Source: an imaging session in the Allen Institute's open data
# A motor cortex neuron whose quickest rewards came in the aftermath of the last

For twenty minutes, one neuron in a mouse's motor cortex controlled a water spout. If the cell fired during a trial, the spout came within reach. Mice usually learn this within minutes. This mouse made no lasting gain, and it still collected water on 45% of trials.

The neuron fired at the wrong time. It was mostly quiet while trials ran, and it burst for seconds after the mouse had drunk. It then often burst once more as the next trial began, pushing the spout halfway home. Success came in streaks. Meanwhile a different group of neurons, with no control over the spout, switched on at the start of trials. The session suggests that a cortical cell's place in the cycle of trying, drinking and waiting can decide what a brain-computer interface does.

## The circuit and the task

The cells lie 125 micrometres deep in primary motor cortex, in upper layer 2/3, of a year-old male mouse. Excitatory neurons in this animal carry the slow calcium indicator GCaMP6s. In general, neurons of this layer combine sensory, thalamic and frontal input, excite one another, and drive the deeper cells that send commands out of cortex. Here 22 hand-picked cells were followed at about 19 frames per second. Activity is given as the percentage rise in fluorescence above a cell's baseline.

On each trial the spout withdrew and a tone sounded. Whenever the chosen neuron, the conditioned cell, grew brighter than a threshold, the spout stepped closer, about a tenth of a second later. Nine steps, about 6 mm, within ten seconds made a hit, and a lick then released water. The spout stayed at the mouth until the next trial, which could not start until the cell had been quiet for half a second.

Two things were particular to this day. Less than five minutes before the main block, the mouse finished a warm-up in which it scored 19 hits in 20 trials. The saved settings indicate that another neuron, here called the warm-up cell, was then in control, although no traces exist from those trials. Also, every trial was followed by one to five seconds of blue light, during which the microscope was blind. The records call this photostimulation and list two earlier brain injections, but not what was injected or what the light targeted. Three rest periods, two of them with similar interruptions, preceded the main block.

## 1. The conditioned cell produced streaks but no lasting improvement

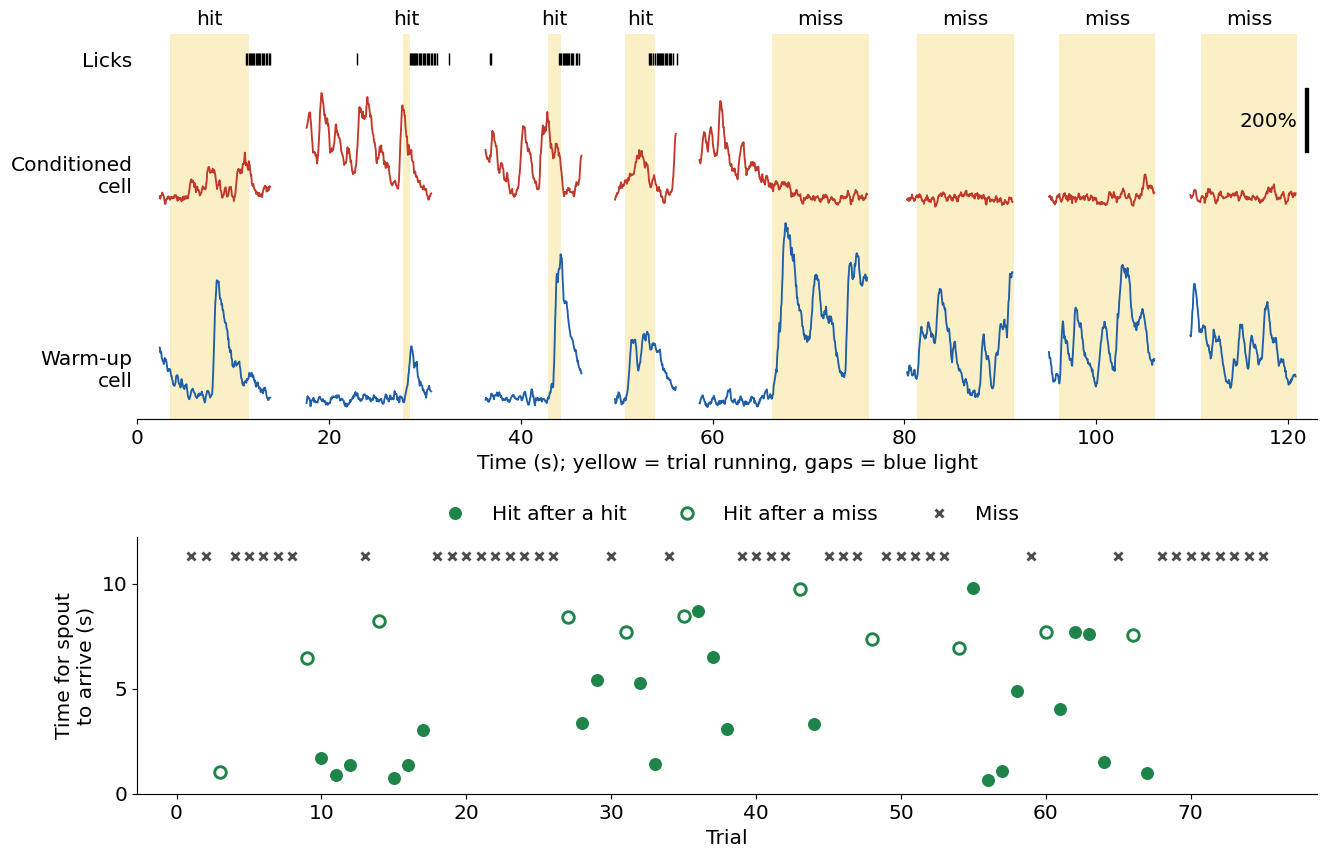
*Top: two minutes in which a run of hits gives way to misses. The conditioned cell bursts between successful trials, and the warm-up cell fires during trials. Bottom: all 75 trials.*

The conditioned cell brought the spout in on 34 of 75 trials. Successive blocks of 15 trials held 7, 5, 9, 7 and 6 hits, and the last eight trials were all misses. The threshold was lowered slightly at trial 41, yet the hit rate went from 48% to 43%. The cell's activity during trials did not grow; if anything it fell a little.

The order of outcomes was far from random. A hit followed 68% of hits but only 28% of misses. Outcomes switched 22 times, where shuffled orders gave 37 (p = 0.0002). Hits that followed a hit took a median of 3.1 seconds, and hits that followed a miss took 7.7.

The task drew no more out of this neuron than rest did. Its resting activity, replayed through the spout's rule, would have succeeded in 24 of 40 ten-second stretches, and in 4 of 9 from the last rest period. Neither differs reliably from the real hit rate.

The group that recorded this session reports that hit rates typically rise by about 23% within 40 trials, as the conditioned cell becomes more active just before reward (Daie and colleagues, bioRxiv, 2026). This mouse also rose, from 3 hits in the first ten trials to 7 in trials 31 to 40. But the rise was within chance, came with no growth in the cell's activity, and did not last.

## 2. The cell fired after licking, when its activity was useless

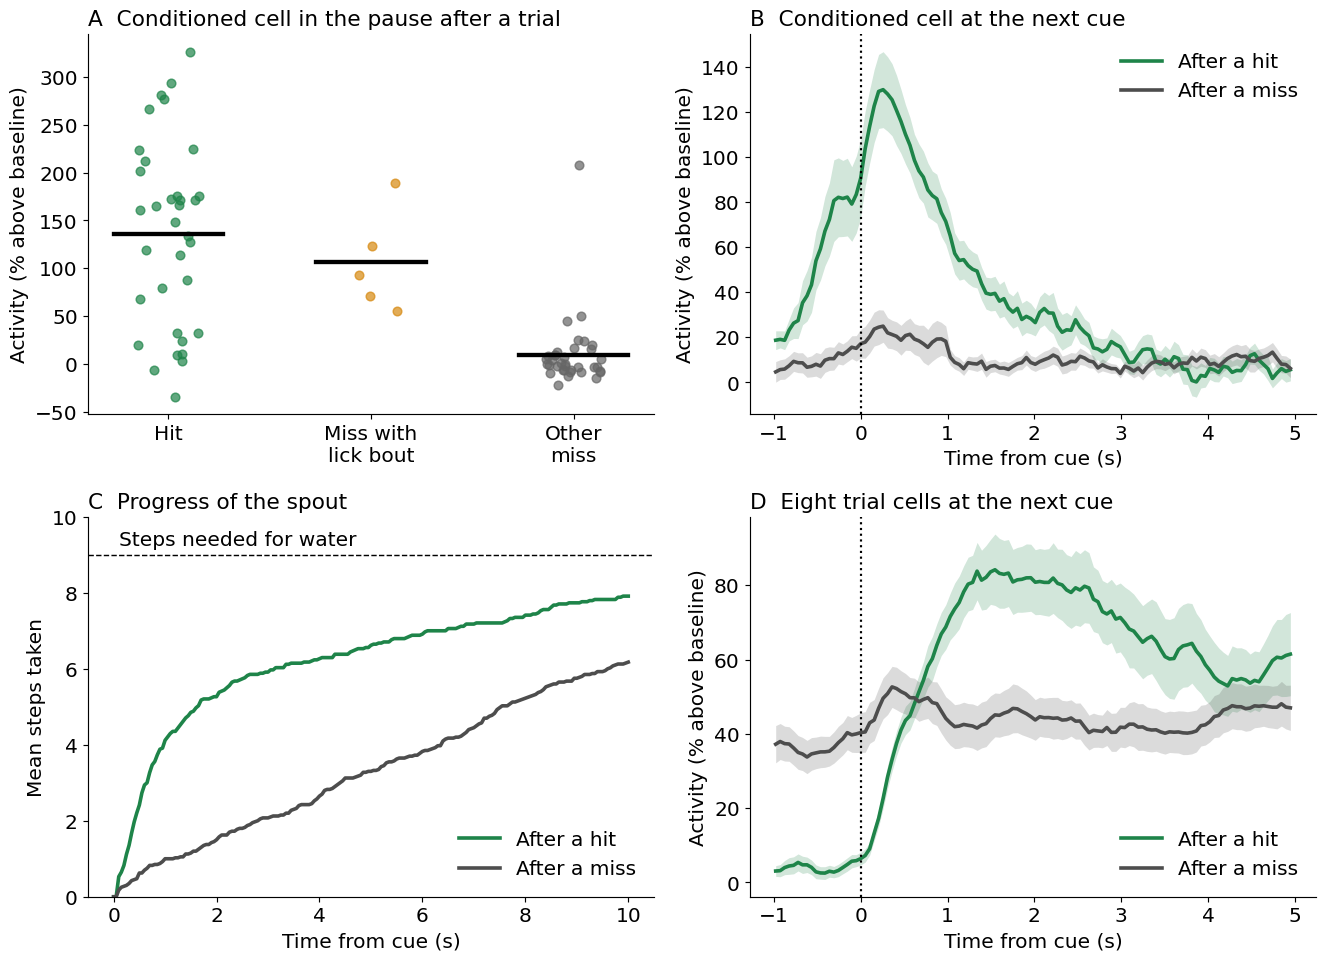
*A: each dot is one pause, one to two seconds after the light, and bars are means. B to D: the following trial, split by the previous outcome. Shading is the standard error.*

The conditioned cell averaged 18% above baseline while trials ran and 118% in the pauses after hits. Those pauses made up 23% of the observable time but held 73% of the cell's above-threshold signal. Trials made up 61% of the time and held 15%. The cell even delayed its own next opportunity, as Daie and colleagues also saw in mice that learned. From the end of the light to the next tone took a median of 7.7 seconds after a hit and 2.3 seconds after a miss.

That waiting rule inflates the comparison, because pauses last as long as the cell is active. But the difference was just as clear at a fixed moment, one to two seconds after the light. There the cell stood at 136% after hits and 21% after misses. The light came after both outcomes, so it cannot be the whole cause.

Water was apparently not required. On five misses the spout came close enough for the mouse to give it a bout of licks, unrewarded. The cell exceeded 50% in the pause after all five, averaging 106%. It did so after only 2 of the other 36 misses. Five trials are few, and they were also near misses, so licking cannot be separated from the spout's nearness or a disappointed expectation.

During drinking itself the cell was low, about 22% a second after the water arrived. It climbed to 80% by two seconds, as the lick bout neared its end. A reasonable guess is that it belongs to whatever follows licking, such as swallowing, mouth movements or settling back into posture. The ends of most bouts were hidden by the light, and in seven visible unrewarded bouts the cell did not rise consistently after the last lick.

## 3. A fresh burst gave the next trial a head start

The waiting rule guaranteed only a brief lull. The tone came about three quarters of a second after the rule was met, and around then the cell often burst again. In the first 0.7 seconds of a trial it averaged 116% if the previous trial had been a hit and 21% if it had been a miss. Longer pauses do not explain this. Among equally short pauses, the values were 120% and 11%.

The spout accordingly took 4.9 steps in the first second and a half after a hit, against 1.2 after a miss. From two seconds onward the advantage was gone, with 0.67 and 0.64 steps per second. Nearly the whole benefit of a previous success was delivered at the starting line. As the spout's rule favours, trials that opened with the cell above 50% succeeded 24 times in 28, and the others 10 times in 47.

The 11 fastest hits, each under two seconds, look like expert performance. But ten followed a hit, and the eleventh followed one of the misses with licking. In seven of them the cell was already above 50% before the spout withdrew or the tone sounded.

Other opening bursts were probably triggered by the tone or the moving spout. After 21 of the 34 hits the cell was still below 50% when the spout withdrew, and it then rose from 21% to 82%. From a quiet start after misses it rose only from 5% to 20%. Licking may leave the cell more excitable, although a more active pause after a hit did not predict a larger opening burst. The stimulus also differed: after a hit the spout left the mouth and travelled about 6 mm, and after a miss about 3.6 mm, mostly from out of reach.

The likely mechanism is a loop that runs through the apparatus. A hit brings licking and leaves the spout at the mouth, one or both set up the next opening burst, and that burst brings water. The evidence is correlational, and a slow swing in motivation could add to the streaks.

## 4. A silent cell still moved the spout halfway

On 24 misses the conditioned cell produced no clear calcium event. The spout nevertheless advanced an average of 4.7 of its nine steps. The threshold lay only about one and a half to two noise standard deviations above the quiet cell's signal, so single noisy frames could trigger a step. Over the whole block, 52% of steps came when the cell's half-second average was below threshold.

Noise alone almost never finished the job. In replays it gave three steps per trial at the original threshold and nearly six at the lowered one, and it reached nine in under 1% of trials. A hit thus needed some real firing, but an opening burst worth five steps could be completed by noise.

This may bear on the failure to learn. The approaching spout is the feedback from which the brain must discover which neuron matters. Here about half of its movements said little about that neuron, and many of the rest came from opening bursts after a hit. Yet mice learn under the published protocol, whose low threshold should also let noise through.

## 5. Eight other cells switched on as trials began

Eight of the 22 neurons, including the warm-up cell, rose reliably at trial onset. After a hit these trial cells were almost silent through the pause, at 4% above baseline. They reached 81% one to two seconds after the tone (panel D above). The quickest got halfway to its peak in 0.2 seconds and the warm-up cell, among the slowest, in 0.8.

After a miss they were already on before the tone, at 36%. They still gave a small, brief response, reaching 51% in the first second (p = 0.0005) and falling back to 44% in the next. They look like a state of trying, or the movements that go with it, which the trial starts and licking ends. They were as quiet after the five misses with licking, at 6%, as after hits. The end of the blue light could contribute to their activity after misses, but it did not switch them on after hits.

The warm-up cell averaged 114% during the 41 missed trials. Had it still been connected, the same activity would have delivered water on 37 of them, in a median of 1.9 seconds. This argues against the mouse having been inert during its failures. It does not prove that the mouse was clinging to a learned solution, because the same cell's resting activity would have succeeded in 31 of 40 stretches. It may simply be an easy cell, tied to a movement the mouse often makes.

The group's activity on misses faded from 70% in the first 14 misses to 41% in the last 14, while baseline brightness across the population held within about 2%. Waning effort or thirst would fit, though a drift of a few micrometres in the image may contribute.

## 6. The task separated cells that fired together at rest

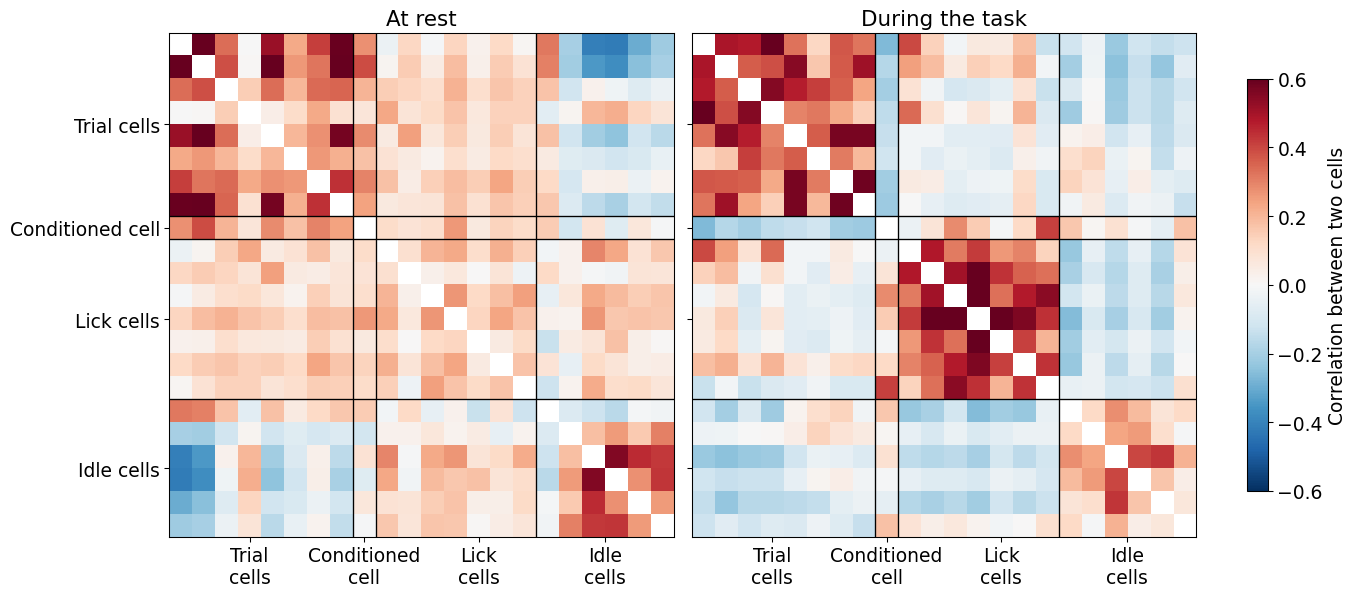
*Each square is a pair of cells. Red pairs rise and fall together, and blue pairs alternate. The conditioned cell's stripe against the trial cells turns from red to blue.*

The other 21 neurons fell into three groups: the eight trial cells, seven lick cells, and six idle cells that were busy at rest. Twenty of them kept their group between the two halves of the block.

The trial cells already formed an ensemble at rest, with a mean pairwise correlation of 0.32, against 0.38 in the task. The conditioned cell was a loose member of it. At rest it correlated positively with all eight, averaging +0.24. During the task it correlated negatively with all eight, averaging −0.18. With the warm-up cell the change was from +0.28 to −0.27, and both values lay outside the range produced by shifting the traces in time.

This is unexpected. From rest alone, one would predict that whatever drove the warm-up cell would also recruit the conditioned cell, making the handover easy. In the task it barely did. Its link to the group was already weakening, however, from +0.27 in the first rest period to +0.12, within chance, in the last.

Direct inhibition between the cells is not needed to explain the reversal. Within trials their correlation was near zero, and without the pauses after hits it was +0.01. The negative value thus came from their preferring different phases of the cycle, helped by a waiting rule that stretches those pauses. Perhaps the conditioned cell receives two kinds of drive, one shared with the trial cells during spontaneous activity and another that follows licking, and the second dominated in the task. Work in monkeys finds that motor cortex tends to keep its existing activity patterns when an interface changes (Hennig and colleagues, eLife, 2018). This session adds a caution: the patterns seen at rest can misstate which cells will work together in a task.

## 7. Licking had its own sequence, and a few cells sufficed to read it

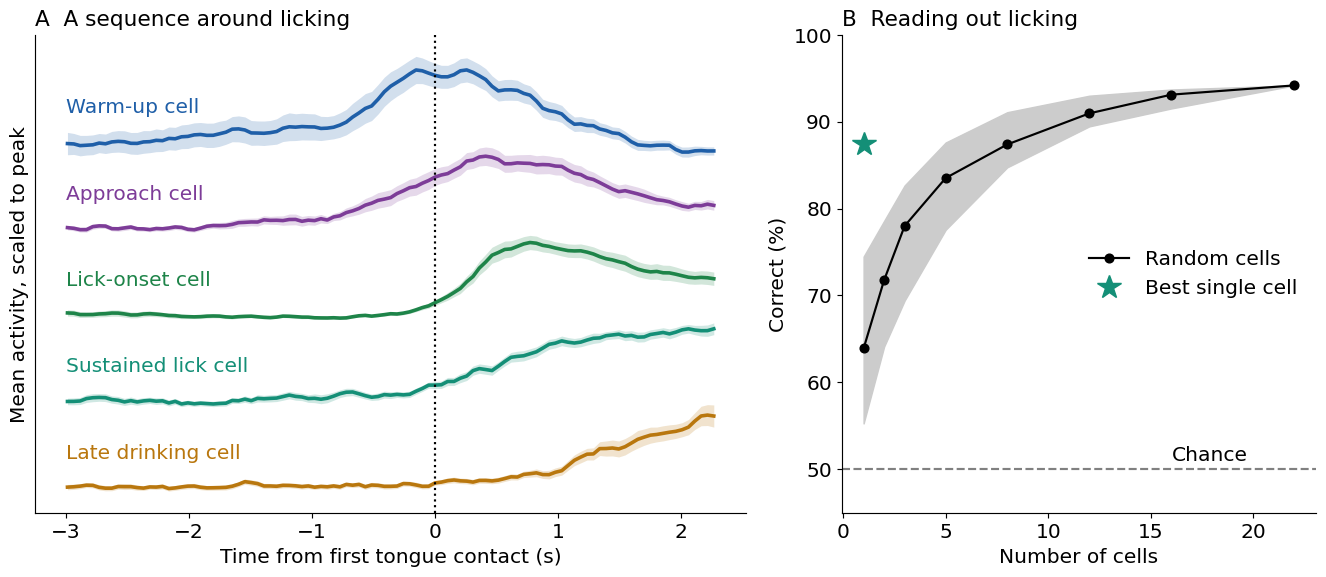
*A: five cells averaged over the 34 rewarded lick bouts. B: accuracy on held-out parts of the session, with licking and non-licking moments weighted equally. Shading covers the middle half of random cell sets.*

The mouse anticipated the spout, first touching it a median of 0.35 seconds before water was released. It then licked about 7 times per second for 2.8 seconds. Three cells besides the conditioned one rose strongly before that first contact. Two were trial cells, which were halfway up about half a second ahead. The third, an approach cell, began to climb 0.7 seconds ahead and was halfway up at 0.26 seconds. Its rise was weak before the fastest hits, 33% against 119% before slower ones, so licking could start without much of it. It may reflect expectation or reaching with the tongue, since licks that missed the spout went undetected.

A lick-onset cell reached half its peak 0.3 seconds after contact and peaked at about 350%. A sustained lick cell followed at 0.6 seconds and a late drinking cell at 1.3. The slow indicator blurs these times, and steady firing would also look like a gradual climb. The late cell reached 134% in rewarded bouts but only 19% in nine unrewarded ones. Those bouts were much shorter, so it may need either water or prolonged licking. The lick cells were strikingly specific: six of the seven were active no more than about 2% of the time at rest.

The sustained lick cell alone told licking from non-licking half-seconds with 87% accuracy. A typical single cell gave 64%, three random cells 78%, eight 87% and all 22 gave 94%.

Four of the six idle cells were suppressed by trial onset, licking or both. The remaining two were the only cells of the 22 with no reliable response to the tone, the approach, licking or the outcome, though both dipped slightly during licking and one was quieter in trials that followed a hit. They were active, meaning more than 60% above baseline, for 6% and 19% of the task and for more of each rest period.

## How far this goes

These are 22 selected cells in one mouse, so the group sizes are not a census of layer 2/3. Their signals include some light from surrounding tissue, but a shared glow cannot readily make cells move in opposite directions, as half of all pairs did in the task. Measured brain motion accounted for 8% of the conditioned cell's variance and 14% of the warm-up cell's, and their correlation stayed negative, at −0.22, without it. Body movement and arousal were not measured here, and either could be what the trial cells and the conditioned cell actually follow.

Why no lasting learning appeared remains open. The cell's timing, the noisy feedback and the short block are all candidates. So is the blue light, which had no unlit trials for comparison, although it also followed the successful warm-up trials. The conditioned cell's time spent active fell from 34% to 23% to 11% across the three rest periods, the last two with the interruptions, which could reflect the light or simply passing time.

What the session does show is that fast, repeated successes need not mean that a neuron has come under the animal's control. This cell's best trials appear to have been set up largely by the trial before.

